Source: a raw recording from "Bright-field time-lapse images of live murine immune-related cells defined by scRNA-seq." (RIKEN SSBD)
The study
The depositors filmed single live mouse cells in bright field, then isolated each with an automated cell picker and profiled it by single-cell RNA sequencing, which gave its type. One set covers three cell lines (T cell, leukemia, hematopoietic progenitor); another covers primary blood CD4+ T, CD8+ T and B cells.

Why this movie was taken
It is one of many recordings in a collection pairing label-free movies with sequencing-defined types. This cell was assigned to the leukemia line; the lines were imaged as a mixture (inferred from the file name). No treatment, stimulus or control is recorded; medium, temperature and substrate are unknown. Greyscale transmitted light, 20x objective, one focal plane; brightness is optical contrast and depends on focus, not a reporter. 30 frames, 1 min apart, 0 to 29 min. The field is 32 x 32 µm, enlarged 4x from 100 x 100 px (0.08 µm per pixel as shown), with fixed contrast and no averaging. The crop appears re-centred on the cell in each frame (inferred), so travel cannot be measured. No structure is labelled.

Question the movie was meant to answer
What do the shape, outline and internal bright-field texture of this cell look like over 29 min, and do they change?

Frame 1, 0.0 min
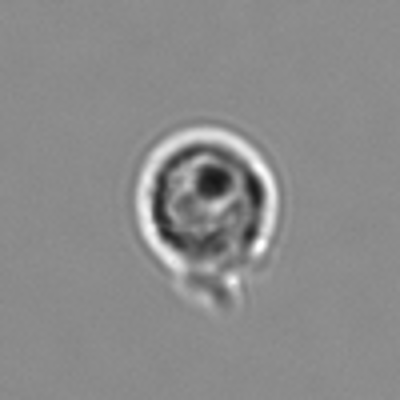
This is a single mouse leukemia-line cell, identified by sequencing after filming. Most leukemia lines grow in suspension, and blasts typically have a large nucleus in a thin layer of cytoplasm. Beneath the membrane, an actomyosin cortex under tension pulls the cell toward a sphere. Where the cortex weakens or detaches, pressure can push out a bleb, while local actin assembly can drive a pseudopod or, in a polarised cell, myosin can gather a trailing uropod. With no stimulus recorded, the movie probes how much an apparently undisturbed cell reshapes itself over half an hour.

The cell now combines a tense, nearly spherical body, roughly 11 µm across, with one polarised site: the smooth refractive rim is interrupted at one pole, where an irregular projection extends about 3 µm. Its uneven form and internal contrast suggest a pseudopod or uropod more than a simple hemispherical bleb, but one frame cannot show whether it is growing or retracting, and attached debris remains possible. Inside, a compact dark body about 2.5 µm wide lies away from the projection. It could be a prominent nucleolus, a vacuole or a dense inclusion, since contrast depends on focus. The intact rim and textured interior give no clear sign of lysis.

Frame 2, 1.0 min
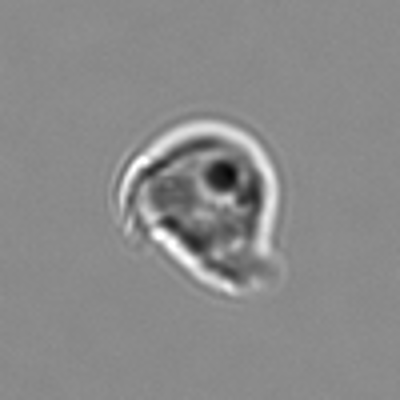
The cell has abandoned its nearly round shape within a minute, so its cortex is being actively remodelled. Two sites now bulge at either end of a newly flattened flank about 8 µm long. Beside one end, the rim steps outward into a thin crescent of two or three fine parallel lines, which ends freely just past the corner of the flank. This fits a thin actin-rich fold or sheet seen nearly edge-on better than a bleb, which should form a smooth closed dome, although a bleb lifted off its cortex is not excluded. Neutrophil-like cells build such free-standing sheets, which differ from blebs in being filled with branched actin (PMC5614560). At the other end the rim fades into a smooth, pale lobe, where the irregular projection has either changed form or been replaced. That makes passive debris less likely.

Uneven actomyosin tension probably pulls the flank flat while its ends protrude, but rolling of the cell could contribute to the change in outline. The dark body keeps nearly the same size and looks rounder, so it is a discrete structure that withstood the deformation; whether it is a nucleolus, vacuole or inclusion remains open.

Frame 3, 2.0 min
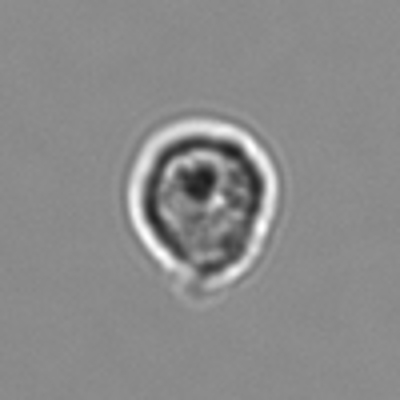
The cell has largely rounded up again within a minute, so the flattened flank and crescent at 1.0 min were a reversible deformation. A nearly continuous refractive rim now encloses a slightly egg-shaped body, about 12 by 13 µm. The crescent was probably drawn back or folded flat as actomyosin tension evened out. Its loss within a minute does not identify it: free actin sheets in neutrophil-like cells last about 60 s (PMC5614560), and blebs are reported to retract over 1-2 min (PMC4632591).

One pole remains open: the rim breaks at the narrow end, where a pale lobe extends only about 1-2 µm. It may be the earlier lobe shrinking or a new one. The lobe and dark body have shifted in opposite rotational directions, so a simple in-plane turn of a rigid cell cannot explain both; out-of-plane rolling could still contribute.

The dark body now looks notched and less uniform, weakening my earlier impression of a single, undeformed sphere. It may be lobed or overlap a neighbour, although a focus shift could also alter its appearance.

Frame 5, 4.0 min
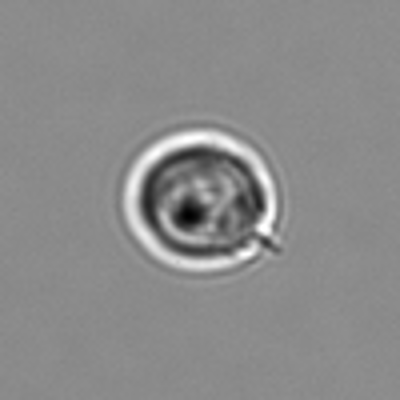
The cell flattens and rounds up a second time, so its cortex seems to cycle between uneven and uniform tension. At 3.0 min it again has a flattened flank between two corners, as at 1.0 min. By 4.0 min the body is nearly round, about 11-12 µm across, with one narrow interruption in the rim. The dark body and projection shift by different amounts, so rolling may expose the same flat face repeatedly.

The projection now looks like a straight, thin spike, reaching just past the rim. At 3.0 min a similarly straight line starts at one corner and crosses part of the cell, with a second line nearly parallel to it. Both views could be a thin actin-rich fold seen edge-on, which would make the earlier pale lobe the same kind of fold seen more face-on and agrees with the fold reading of the crescent at 1.0 min. A filopodium, retraction fibre or attached stiff debris remains possible.

The dark body is compact and round again at 3.0 min, so its notch at 2.0 min was probably overlap or focus rather than true lobing. Its identity remains open.

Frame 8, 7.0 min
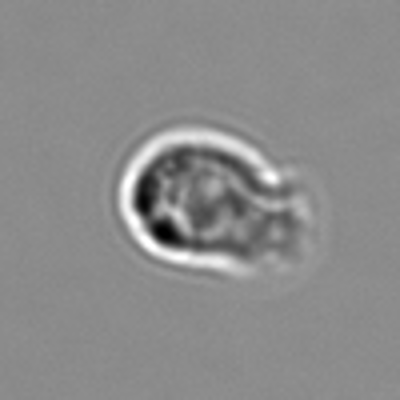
The cell breaks its round symmetry and polarises, spreading a broad protrusion from the pole that carried the spike. At 5.0 min that pole is a small pointed corner at one end of a flattened flank, which reaches to a second corner and carries a fine line just outside its rim, as at 1.0 min. By 6.0 min the flank has merged into a cone, with fine lines inside the cell converging on its tip. By 7.0 min the pole is a ragged, low-contrast lobe about 8 µm wide, and the cell is about 15-16 µm long. The lobe lacks the thick refractive rim, so it is probably thin, and its ruffled edge fits an actin-driven pseudopod better than a smooth bleb. The spike was therefore probably a cell-made fold seen edge-on, not debris. Rolling could turn the fold face-on, but the narrowed, elongated body suggests real deformation. A uropod remains possible, because travel cannot be measured.

The opposite pole stays smooth and rounded, probably under cortical tension. The dark body now lies elongated against that cortex, beside a second dark patch and outside a paler, rounded central region that may be the nucleus. This favours a cytoplasmic vacuole or inclusion over a nucleolus.

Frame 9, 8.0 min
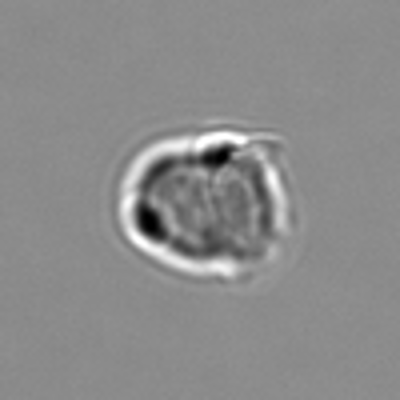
The cell pulls in its broad lobe within a minute and rounds up again, so the polarity seen at 7.0 min was transient rather than the start of stable elongation. It shortens from about 15 to 13 µm, leaving aside a thin flap, and a flattened face with a partly restored rim replaces the ragged lobe. Collapse of the lobe's actin network and cortical contraction probably drew it back, although rolling could also hide it. The thin, sharp-edged flap persists at one corner and the rim stays faint at the other, so retraction is incomplete; the flap again fits a membrane fold.

The interior now shows two pale, finely textured compartments divided by a narrow cleft. They may belong to one indented or folded nucleus, as in some leukemic blasts; alternatively, the cleft is a surface fold crossing over the nucleus, like the straight line at 3.0 min. Two nuclei cannot be excluded, but no division furrow is visible.

Two equally dark patches lie outside these compartments, nearly 8 µm apart, one at the cleft's mouth. If they are the earlier pair, they have separated or the cell has rolled. Both positions further weaken the nucleolus reading, while thick cytoplasmic pockets are another possibility.

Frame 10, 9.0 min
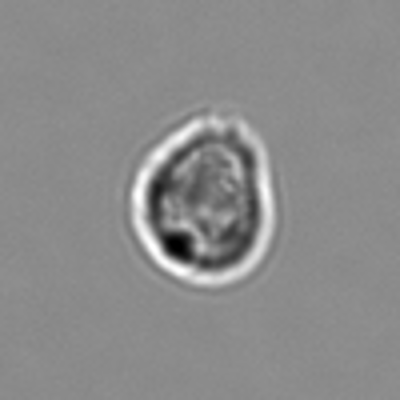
The cell finishes drawing in its broad front and becomes a compact pear, about 11-12 by 14 µm, with a thick refractive rim around nearly its whole edge. The faint, flattened face of 8.0 min is gone; only a notched gap about 2-3 µm wide remains at the narrow pole. Cortical tension has probably spread back over the former lobe, leaving one residual fold or weak site there.

The gap and the dark body have shifted the same way by roughly 35-40°, if the gap descends from the flap's corner, so the cell probably also turned in plane.

The dark body persists against the cortex at the blunt end, and a pale boundary curves around it as if it indents the nucleus, which fits a cytoplasmic vacuole or inclusion. The second patch has no equally dark counterpart, so it was either a focus-dependent thick pocket or a second body that has rolled out of focus. The cleft is also no longer clear: the interior resembles one irregular nucleus, weakening the two-nuclei reading, although rolling could hide the cleft.

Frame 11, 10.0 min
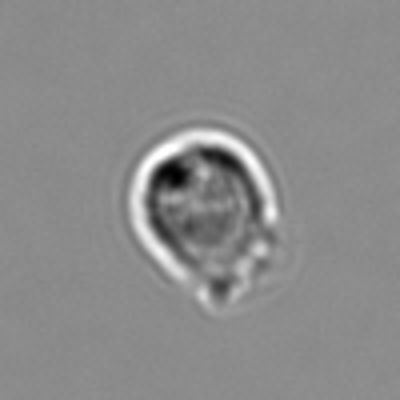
The cell reopens its narrow pole into a broad ragged front, three minutes after its last one. The residual gap, 2-3 µm wide at 9.0 min, is now a face about 8 µm wide between a pointed corner and the blunt end of the rim. A faint outer line 2-3 µm beyond the face may be the edge of a very thin sheet, though diffraction could contribute. Renewed actin assembly where the cortex had not fully closed is the likely cause.

The front and dark body stay almost opposite each other while both shift by roughly 120° in the same direction. The whole cell has therefore probably turned in plane or tumbled end over end, rather than building a front at a new site. This qualifies my 8.0 min note: the protrusion was transient, but the polar axis probably persisted through its retraction.

A pale boundary partly encloses one central oval, supporting a single nucleus. The dark body remains outside it under the rear cortex, beside a separate dark crescent that is probably thick cytoplasm.

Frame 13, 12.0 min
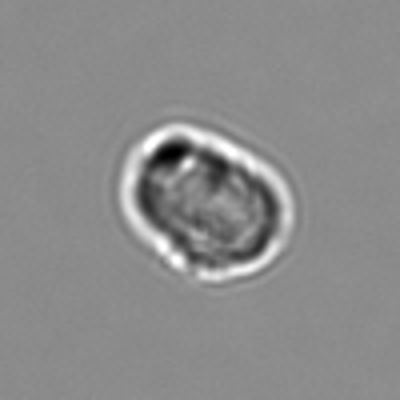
The cell takes back its broad front within a minute, rounds up, then lengthens without reopening it. At 11.0 min a refractive rim encloses a nearly round body about 12 µm across, with a faint bulge at a small rim break. By 12.0 min the cell is an oval of about 11 by 14 µm with both ends smooth, and the only break is a beaded notch on one flank, perhaps crumpled membrane or a short fold. Uneven cortical contraction, squeezing the flanks, probably drives this second change, though rolling could contribute.

The dark body stays in nearly the same place while the breaks appear at different angles from it. This weakens my 10.0 min inference of a persistent polar axis: weak sites probably form and heal around the cortex, although out-of-plane tilt remains possible.

The dark body is flattened under the cortex at one end. A dark wedge now enters from the flank between two paler regions, again favouring an indented nucleus. A separate round spot, about 2 µm wide at 11.0 min, might be a nucleolus, but it is not distinct at 12.0 min.

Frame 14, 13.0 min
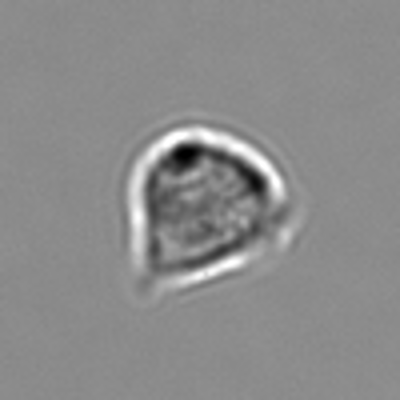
The cell loses its oval shape and flattens one side again, as at 1.0, 3.0, 5.0 and 8.0 min, with a protrusion at each end of the flat face. The face is about 12 µm long, lies opposite the dark body and includes the flank notched at 12.0 min. Its middle keeps a refractive rim, unlike the ragged fronts of 7.0 and 10.0 min, so it is probably cortex pulled taut between two corners. One corner is a small, low-contrast lobe. At the other, the rim breaks for about 3 µm around a faint flap, which fits a thin actin-rich fold, though a small bleb remains possible.

The dark body shifts only about 1 µm, so in-plane turning cannot explain the new outline; out-of-plane tilt could contribute. The body is rounder again, so its flattening was reversible or a matter of viewing angle. The wedge between the paler regions has gone, making nuclear indentation less certain, and a second dark patch near the flap may be thick cytoplasm or a second dense body.

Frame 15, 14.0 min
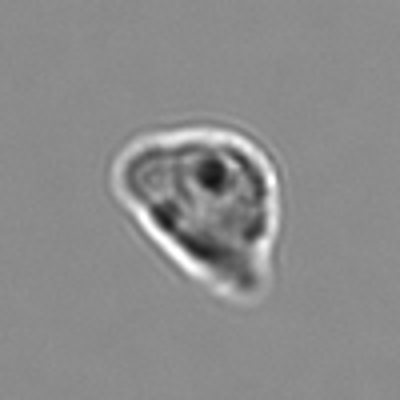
The cell now polarises into a teardrop about 16 µm long. It draws out a single tapered pole while the opposite end narrows into a rounded lobe. The taper extends about 4 µm beyond a concave shoulder and looks smooth and fairly dark, without the mottled texture of the main body, so it is probably thick cytoplasm that excludes the nucleus. A dim but nearly continuous rim encloses it, unlike the ragged sheets at 7.0 and 10.0 min. It could be a contractile, uropod-like tail or a blunt pseudopod; without travel, front and rear cannot be assigned. One flank remains flat and taut, but the thin flap is gone.

The dark body has left the cortex and appears as a 2-2.5 µm sphere amid paler texture. Rolling could carry a cytoplasmic vacuole or inclusion over the nucleus, but this position makes a nucleolus harder to exclude than I suggested earlier. Curved dark boundaries now set off the rounded lobe, reviving the possibility of a folded nucleus.

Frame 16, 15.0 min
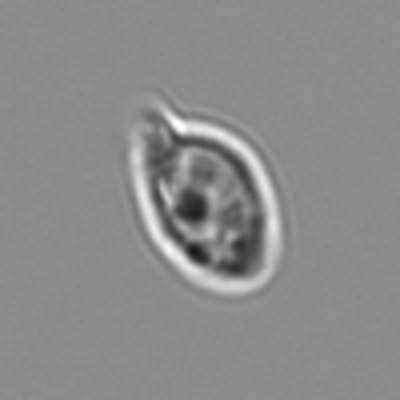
The cell stays strongly polarised but now carries its protrusion at the opposite end. The smooth taper of 14.0 min has been replaced by a rounded pole under a continuous rim, while a neck about 3 µm wide opens at the other end and the whole cell reaches about 17 µm. The neck is mottled and streaked, its tip has almost no rim, and one side is a straight, sharp edge. A ruffled actin sheet or fold, fed by cytoplasm, probably fits better than a smooth bleb.

The cell may have withdrawn the taper and built a new protrusion, or turned end over end. An in-plane half-turn should move the concave shoulder to the other flank, but it stays on the same flank, while the dark body crosses the long axis. Rigid turning therefore explains the change poorly.

The dark body keeps its size inside or over one pale oval. The rounded lobe's internal boundary has gone, weakening the folded-nucleus reading again, while a nucleolus or overlying vacuole both remain possible.

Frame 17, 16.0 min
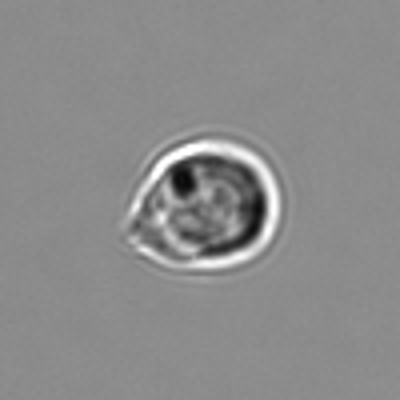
The cell becomes compact within a minute, taking in most of the neck so that only a short, pointed pole remains. It shortens from about 17 to 12-13 µm while staying nearly as narrow, about 10.5-11.5 µm, so its projected area drops by about a fifth to the smallest of the recording so far. A cell that simply contracted toward a sphere should also widen in plane; this one has probably partly tipped its long axis out of view, or thickened in depth. Its refractive rim thickens, which agrees with either. Renewed cortical contraction and loss of the neck's actin support probably contribute to the neck's disappearance.

The pole has shifted by roughly 75° since the neck was visible. If it is the neck's remnant, the cell also turned, but the dark body's move to the flank cortex does not match a simple in-plane turn, so rolling or internal movement is needed too.

The dark body now lies under that cortex, at the edge of a rounded, mottled compartment that is probably the nucleus. This again favours a cytoplasmic vacuole or inclusion over a nucleolus. A broad dark crescent separates this compartment from the blunt pole, probably thick cytoplasm, and no clear cleft supports a second nucleus.

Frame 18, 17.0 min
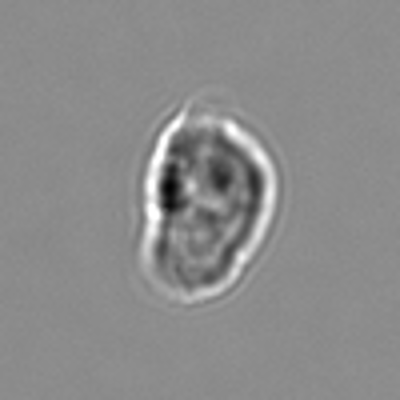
The cell ends its brief rounding and lengthens again, from about 12-13 to 15 µm. A shallow waist about 8 µm across marks off a lobe with a thinner, fainter rim. Uneven cortical contraction probably squeezes cytoplasm into this softer end; the waist is too shallow to suggest division.

The old pointed pole has closed, while a 3 µm break opens at the end opposite the lobe. A faint, smooth dome rises about 2 µm beyond it, farther than the diffraction fringe elsewhere. This fits a bleb better than the ragged fronts did, although a thin actin sheet remains possible. The break lies about 100° from the old pole, but the dark body shifts only about 1 µm, so an in-plane turn cannot explain both; out-of-plane rolling could contribute.

The dark body now forms a beaded strip under the cortex, so it may be a cluster of vacuoles or granules rather than the single body I described. A separate 2 µm spot within the paler interior could be a nucleolus, perhaps a faint ring at 16.0 min brought into focus.

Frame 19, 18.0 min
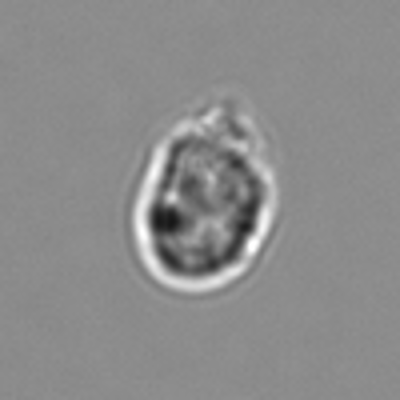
The cell turns its smooth dome into a ragged protrusion at the same pole, while its opposite end becomes a broad, rounded cap. The protrusion is now about 5-6 µm wide and 3 µm long, streaked and mottled, with no thick rim. This weakens my 17.0 min preference for a simple bleb: the dome was more likely the faint start of an actin-rich fold or ruffle. In other cells, though, blebs also gain actin and crumple as they retract, so a collapsing bleb remains possible.

The soft lobe has been drawn back and its waist nearly erased, leaving only a small kink on one flank. Cortical tension has probably evened out there, pushing cytoplasm toward the protruding pole, although tilting could contribute.

The dark body moves about 2 µm along the cortex toward the rounded cap and appears as a compact pair, supporting a cluster of vacuoles or granules. The candidate nucleolus is no longer distinct. A dark band borders much of the paler interior, consistent with thin cytoplasm around one large nucleus.

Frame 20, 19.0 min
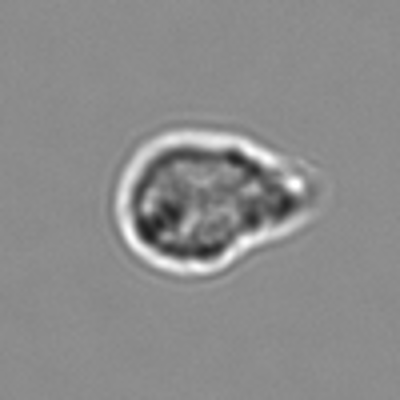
The cell smooths over the cortex where its ragged protrusion stood and narrows into a tapered pole about 70° away, making a teardrop roughly 16 µm long. The taper extends about 5-6 µm beyond a concave shoulder, which lies near the flank kink of 18.0 min. Refractive rims run along both its sides and fade only at the tip, beside a bright spot and a faint fringe. Cortical contraction probably squeezes cytoplasm into this pole while a small actin fold remains at its end. It resembles a uropod, but a pseudopod remains possible because travel is unknown.

The dark body hardly moves, so a rigid in-plane turn cannot have carried the old protrusion here; a shift in the protruding site, or out-of-plane rolling, fits better. It now separates into several dark beads near the rounded end, strengthening the vacuole or granule cluster reading. The finely textured, probably nuclear region stays in the broad body, while darker, lumpy cytoplasm fills the taper.

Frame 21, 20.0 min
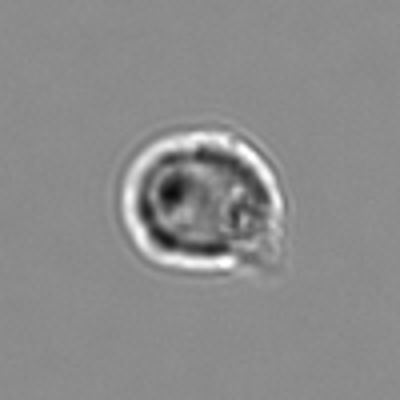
The cell draws most of its tapered pole back into the body within a minute and rounds up, leaving a thin, ragged corner. It shortens from about 16 to 13 µm and the concave shoulder disappears, probably because cortical contraction returns the taper's cytoplasm to the main body. The refractive rim still breaks for about 5-6 µm around the corner, where faint, streaked edges fit a residual actin fold or ruffle better than a smooth bleb.

The corner and dark body have both shifted by roughly 45° in the same direction, so this may be the same pole after an in-plane turn combined with retraction. Dark, lumpy cytoplasm remains between the corner and the paler interior, supporting that continuity.

The dark body is again one compact spot, about 2 µm wide, with a pale curved boundary between it and the cortex. It therefore lies within or over the probable nucleus, which weakens my 19.0 min granule-cluster reading and makes a nucleolus plausible again; an overlying vacuole remains possible.

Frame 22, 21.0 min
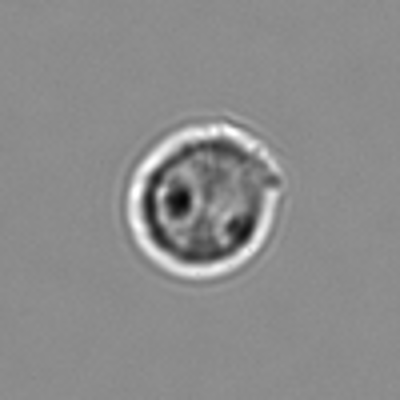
The cell finishes rounding up, becoming a near sphere of about 12 by 13 µm, one of its most relaxed outlines so far. The ragged corner of 20.0 min has gone, and a thick, continuous rim now covers its site. The residual fold was probably absorbed as even cortical tension returned. A dark notch about 1 µm wide remains in the rim, roughly 60° from the old corner. The rim beside it is thin and beaded and steps slightly outward, which fits crumpled membrane or a small fold better than a bleb.

The dark body shifts only about 1 µm. In-plane turning alone therefore fits poorly: the corner probably closed while another weak site opened or persisted, though rolling could contribute. Beneath the healed site, a second dark structure touches the cortex and is nearly as dark as the first, about 6 µm away from it; it may be another compact body rather than thick cytoplasm.

A pale halo now surrounds the first dark body. A nucleolus within a nuclear lobe could look like this, but so could a refractile vacuole, since diffraction alone can make a halo.

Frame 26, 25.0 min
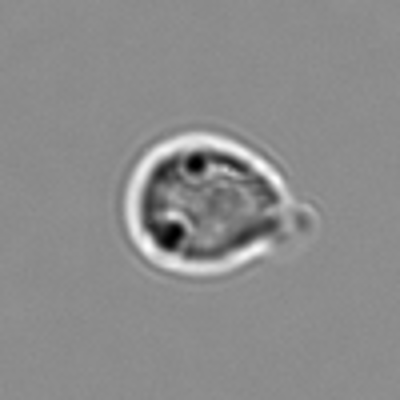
The cell stays rounded for about two more minutes, with length and width within about 5% of each other at 22.0 and 23.0 min, then breaks symmetry and forms a teardrop about 15 µm long. The weak site narrows from a gap at 22.0 min to a small spike at 23.0 min. At 24.0 min a thin flap emerges there, and the flank from the flap to an opposite corner is drawn flat with a dim rim; then a round-edged knob about 2-3 µm wide tips the taper. Cortical contraction probably squeezes cytoplasm toward this site; the knob could be a bleb or a curled actin fold.

This pole stays within about 25° while the interior rearranges, so the cell may be rolling around its long axis, though internal movement is possible. A straight line runs inward from the rim at 22.0 min, and another crosses the rim elsewhere at 23.0 min; both resemble the line at 3.0 min, so surface folds seen edge-on fit better than a nuclear fold.

Three compact dark bodies are visible at 23.0 min, two of them only about 2 µm apart, and by 25.0 min two indent opposite flanks of the paler, probably nuclear region. This favours cytoplasmic vacuoles or inclusions over nucleoli. Most are about 1.5 µm wide, smaller than the 2.2-2.5 µm body of the first minutes, which may therefore have been a cluster. My earlier tracking of "the dark body" may have switched between them, weakening the arguments against simple turning.

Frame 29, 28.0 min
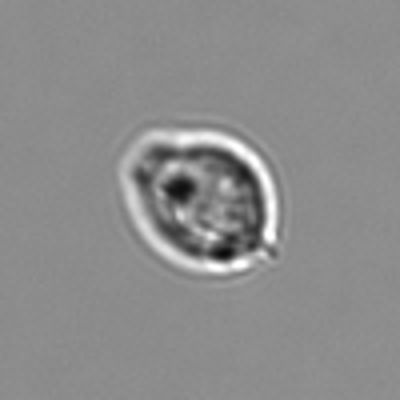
The cell keeps cycling between drawing in and pushing out one pole, then ends with a deformation at each end. By 26.0 min the knob has gone and the body is nearly round, with a ragged front about 5 µm wide at the same pole. The two dark bodies move only about 1 µm or less meanwhile, so the knob was probably really drawn in rather than rolled out of sight. The front fits a thin actin fold or a collapsing, crumpled bleb. By 27.0 min it has lengthened into a tapered neck between concave shoulders, probably filled by cytoplasm squeezed forward. At 28.0 min the cell is a lemon about 14 µm long, with a short spike at one pole and a blunt, dim-rimmed lobe at the other.

The spike is probably the neck's remnant: the pole and both dark bodies shift the same way by roughly 30-50°, as in an in-plane turn, so the lobe is probably new. One body also moves inward, so some tilt or internal movement is needed. A turn of well over 120° carrying the neck to the lobe is possible but fits the two bodies less consistently.

Two dark bodies stay 6-8 µm apart, supporting discrete vacuoles or inclusions. By 27.0 min one lies at the neck and the other at the rear, so rolling around the long axis alone, which I favoured at 25.0 min, cannot explain their movement.

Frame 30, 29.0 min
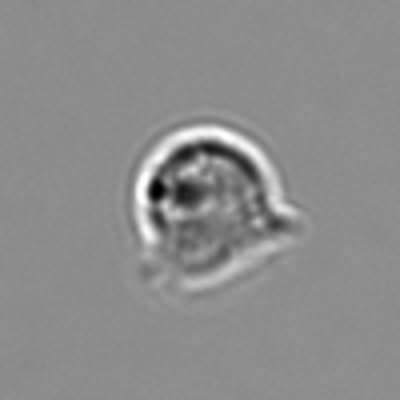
The cell ends the recording by rounding most of its cortex while drawing one flank flat, a pattern already seen at 1.0, 3.0, 5.0, 13.0 and 24.0 min. The blunt lobe has gone and a thick-rimmed dome about 12 µm across stands in its place. The opposite flank has a dim rim and runs between a pointed, cytoplasm-filled corner and a 4 µm rim break with a faint flap, probably a thin actin fold or small bleb. The corner may be the spike, broadened and turned by about 25°.

The two clearest dark bodies now lie only about 2 µm apart. The fainter one, over the paler interior, has hardly moved since 28.0 min; the one pressed against the cortex has newly come into view or moved there. A pair with almost the same spacing and placement was visible at 23.0 min beside a third body, so the cell probably holds at least three, and my 28.0 min picture of a persistent pair was too simple. Their identity stays open.

Over 29 min the cell repeatedly polarised and rounded within minutes, without lasting elongation, division or visible lysis. That suggests a live, unstable cortex, though rolling probably adds to it.

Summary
This leukemia-line cell repeatedly put out and took back local protrusions from a rounded body, probably because tension and actin assembly in its cortex were uneven. It was nearly round with one irregular projection at 0.0 min, and had flattened flanks at 1.0, 3.0, 5.0, 13.0, 24.0 and 29.0 min. It opened broad, ragged, thin-looking fronts at 7.0 and 10.0 min and withdrew each within a minute or two. From 14.0 to 19.0 min its deformations were strongest: a smooth teardrop (14.0), a 17 µm form with a neck (15.0), a compact form that was probably partly tilted out of view (16.0), two elongated forms (17.0, 18.0), then another teardrop (19.0). It was roundest from 21.0 to 23.0 min, then tapered and retracted repeatedly from 24.0 to 28.0 min at a pole that kept nearly the same direction until 27.0. The ragged fronts fit actin-driven folds or ruffles, while smooth lobes and tapers could be cytoplasm squeezed out by contraction. Blebs remain possible: actin sheets in neutrophil-like cells last about 60 s (PMC5614560) and blebs are reported to retract over 1-2 min (PMC4632591), so one frame per minute cannot separate them by timing. Rolling probably contributed, and without travel, pseudopod and uropod cannot be told apart. No elongated shape lasted, and neither division nor lysis was visible.

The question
The movie answers partly. Shape and outline clearly change: the cell alternates between a compact body about 11-13 µm across and polarised forms of 14-17 µm, usually within one to three minutes (compare 0.0, 14.0, 19.0 and 22.0 min). Its thick refractive rim is usually interrupted, thinned or dimmed at protruding sites (0.0, 8.0, 29.0 min). Internal texture also changes, from one dark body (0.0) to two pale compartments (8.0), dark beads (19.0), three compact dark bodies (23.0) and an unequal pair (29.0). What these changes mean is unclear, because rolling and focus could produce many of them in one plane. Three other leukemia cells of the set were more elongated (median length-to-width ratio about 1.5-1.6, against 1.2 here) and reached about 24-27 µm, so this cell shows a rounder version of a deforming habit; four cells cannot define the line.

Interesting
1. The cell polarised repeatedly without keeping a shape, although one pole persisted for several minutes (4.0-7.0, 21.0-27.0). Its cortex may be excitable, or polarity may fail without a stable cue or adhesion. I am confident of the cycling but not its cause. One progenitor-line cell of the set stayed round throughout, so filming alone does not deform every cell, but handling stress in this one is not excluded. Imaging F-actin and myosin in three dimensions, with and without myosin or Arp2/3 inhibition, and on adhesive substrates, would test this.

2. Protrusions took two forms: ragged, rimless fronts (7.0, 10.0, 18.0 min) and smooth, rimmed lobes or tapers (14.0 min). They could reflect actin assembly and pressure respectively. The spike (4.0) and straight lines across the cell (3.0, 22.0) suggest thin sheets seen edge-on; another leukemia cell shows similar lines continuing into its front. Viewing angle could mimic the difference between the two forms, so my confidence is moderate to low. Membrane and F-actin labels imaged every few seconds would show whether smooth lobes start without cortical actin.

3. Compact dark bodies appear throughout, sometimes beneath the cortex and sometimes over the probable nucleus. At least three are present at 23.0 min, mostly about 1.5 µm wide, so the single larger body of the first minutes may have been a cluster. At least some are probably cytoplasmic vacuoles or inclusions; nucleoli remain possible. The cleft at 8.0 min may be nuclear folding or an overlying surface fold. DNA, nucleolar, lysosomal and lipid dyes with focus stacks would distinguish them.

